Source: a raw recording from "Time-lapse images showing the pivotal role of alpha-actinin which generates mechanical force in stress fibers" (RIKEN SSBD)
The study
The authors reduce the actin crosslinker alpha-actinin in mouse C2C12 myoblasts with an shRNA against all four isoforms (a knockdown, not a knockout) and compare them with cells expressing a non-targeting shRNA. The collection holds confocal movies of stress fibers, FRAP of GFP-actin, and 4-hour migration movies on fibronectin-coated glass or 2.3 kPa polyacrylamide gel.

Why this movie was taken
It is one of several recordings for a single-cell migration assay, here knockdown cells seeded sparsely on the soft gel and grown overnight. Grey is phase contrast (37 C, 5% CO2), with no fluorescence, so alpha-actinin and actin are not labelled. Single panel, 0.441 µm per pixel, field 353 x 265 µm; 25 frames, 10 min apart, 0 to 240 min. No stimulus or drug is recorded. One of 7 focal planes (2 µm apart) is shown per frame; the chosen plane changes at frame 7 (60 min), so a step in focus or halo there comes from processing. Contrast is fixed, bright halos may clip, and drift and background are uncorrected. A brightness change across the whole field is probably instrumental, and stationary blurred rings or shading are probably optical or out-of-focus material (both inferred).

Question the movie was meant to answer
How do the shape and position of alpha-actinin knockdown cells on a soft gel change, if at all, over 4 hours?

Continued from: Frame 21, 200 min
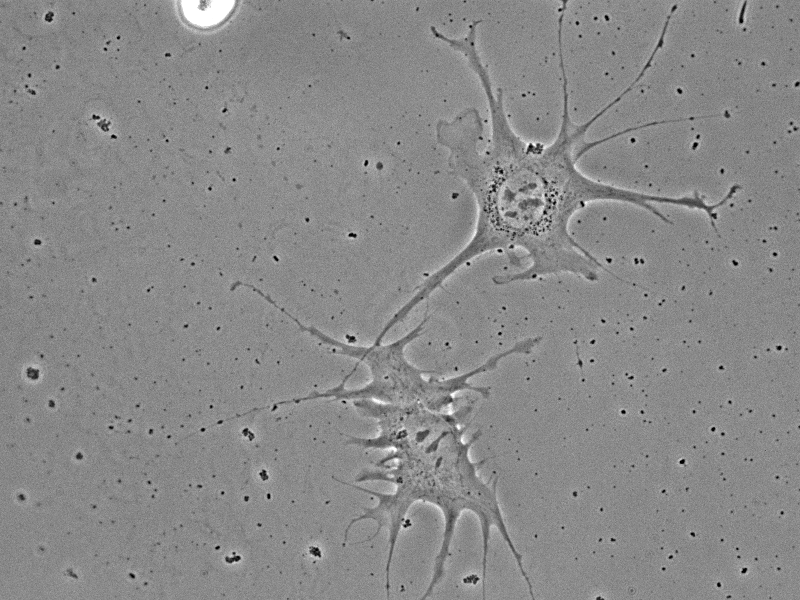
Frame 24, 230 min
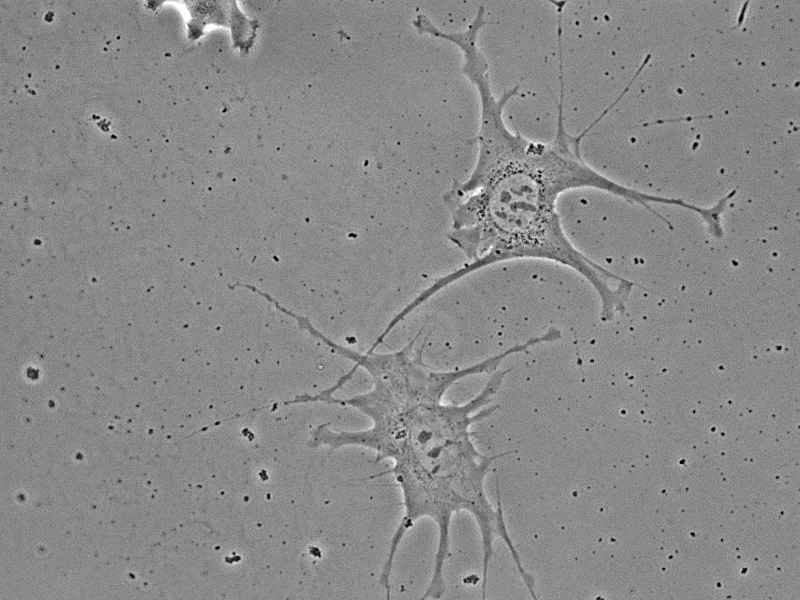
The third cell reverses its rounding and begins to re-attach. It is still a bright sphere at 210 min, puts out two dark lobes by 220 min, and by 230 min spreads ragged lobes about 25 µm into view. Viable, renewed protrusion argues against death. Roughly 50 minutes rounded and then re-spreading, after the visible nucleolus had faded, fits mitosis well, but no chromosomes or separate second daughter are seen, so temporary detachment remains possible.

The lower cell relaxes the indentations above its nucleus by 220 min, supporting local contraction or folding rather than division. Several left spikes give way to one round-tipped finger that extends roughly 17 µm; right-hand fans open, then thin to spikes.

The upper cell reduces its broad lower sheet to one arm reaching about 20 µm farther, joined to the contact cable by a smooth, probably tensed arc. Its left lamella collapses to ragged lobes. One upper-right thread breaks away, leaving beads on the gel, and another shortens by about 27 µm, yet the nucleus shifts only about 4 µm.

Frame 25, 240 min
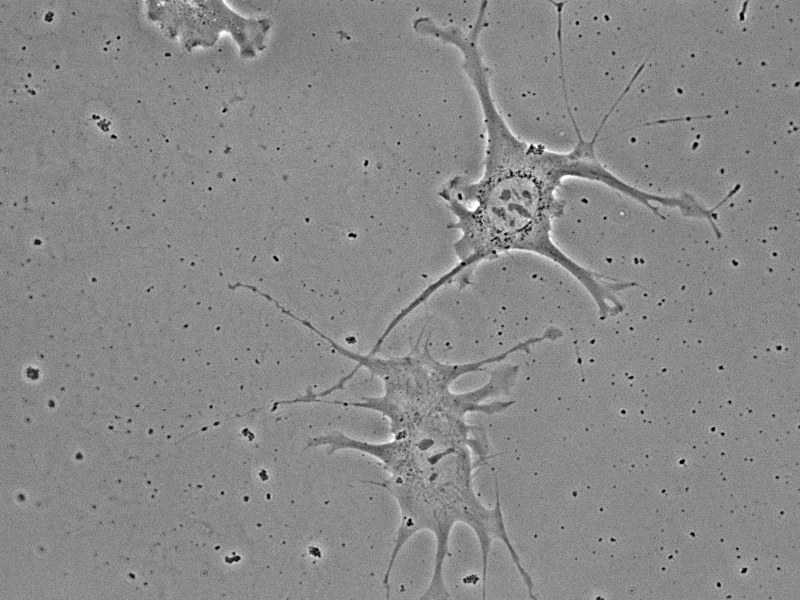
The third cell flattens back onto the gel, extending the recovery seen at 230 min. Its two lobes merge into one continuous sheet with a ragged edge, and its halo fades as it thins, so new adhesions are probably forming under actin-driven spreading. The earlier nucleolar fading favours division, but no second daughter has come into view, so temporary detachment is still open.

The lower cell fills the space between its right-hand spikes with a flat, fan-shaped lamella and opens a smaller lobe below it. Its left finger loses its rounded tip and tapers, and its nucleus shifts about 3 µm away from the neighbour.

The upper cell contracts around a nearly stationary nucleus. Its lower margin draws in, its left lobes shrink and its right arm's fan collapses to a fork, while small ruffles emerge on the right flank. The thinning contact cable holds. After four hours these knockdown cells still remodel vigorously and exchange protrusions rather than keep one front. Even so, the lower cell has crept: its nucleus ends about 30 µm from its start, mostly in a direction away from its neighbour, while the upper cell's nucleus, after moving back and forth, ends about 16 µm away. Whether controls differ needs the other recordings.

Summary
C2C12 myoblasts move by pushing out actin-driven protrusions, gripping the gel through adhesions and pulling on those grips with myosin. Here alpha-actinin-depleted cells kept all the visible parts of this cycle but spread the effort over many competing arms. From 0 to 50 min, fans opened and collapsed within 10-20 min while nuclei shifted by less than 10 µm. Between 50 and 140 min, the two whole cells dropped several long anchors, leaving threads on the gel. Some releases came with nuclear shifts of 6-11 µm away from the lost side, probably from unbalanced traction; at 110 min a lost anchor brought no clear recoil. From 140 to 170 min the lower cell's nucleus made its longest sustained run, about 11 µm away from its neighbour. The third cell's visible nucleolus faded by 140 min; it withdrew its arms from 150 min, was rounded by 160 min and re-spread from 220-240 min. One cable from the upper cell stayed in contact with the lower cell to the end.

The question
The movie answers partly. It clearly describes these cells: shape changes at every interval, with arms replaced rather than one front kept (0, 50, 120 and 240 min). Position changes modestly. The lower cell's nucleus first edges toward its upper left, then advances slowly away from its neighbour (50, 120, 160, 240 min), netting about 30 µm. The upper cell's nucleus shifts back and forth (120, 160, 240 min), netting about 16 µm. Gel debris stays fixed, so drift does not explain this. The third cell is cut off, so its path cannot be measured. With two trackable cells in mutual contact and no control or glass comparison here, no effect can be assigned to the knockdown or to gel softness. Shape alone would not settle it: among other recordings on this gel, spindle-shaped cells appear in both control and knockdown movies, and a branched cell in another knockdown movie.

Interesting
1. The third cell lost its visible nucleolus, stayed round for roughly 50 minutes, then re-spread (140-240 min). Mitosis is the likeliest reading: control cells dividing on the same gel lose their nucleoli just before rounding and re-spread on a similar schedule. Failed division or temporary detachment remains possible, since interphase rounding follows a similar course (PMC10165398) and no second daughter is seen. A histone reporter and a wider field would decide.

2. Thinned arms and abandoned threads were often re-spread (30, 80, 180 min). Residual adhesions or membrane may act as a local memory of earlier paths; in fibroblasts on soft polyacrylamide, filopodial adhesions locally restored lamellipodial activity (PMC4167701). I am moderately confident of the reuse, but chance overlap is possible. Labelled paxillin and membrane would test it, as would laser-cutting threads to see whether new fans still choose those sites.

3. The contact cable persisted while the lower cell's body moved away (120-240 min). It crosses the neighbour's upper-left arm and runs on as a thin strand to the next arm, so it may be a cadherin-linked, tensed junction, or simply an arm overlapping its neighbour and gripping the gel. I am confident of persistence, unsure of adhesion or tension. Cadherin imaging, cable ablation with recoil measurement, and traction microscopy would separate these; matched controls would show whether the knockdown matters.

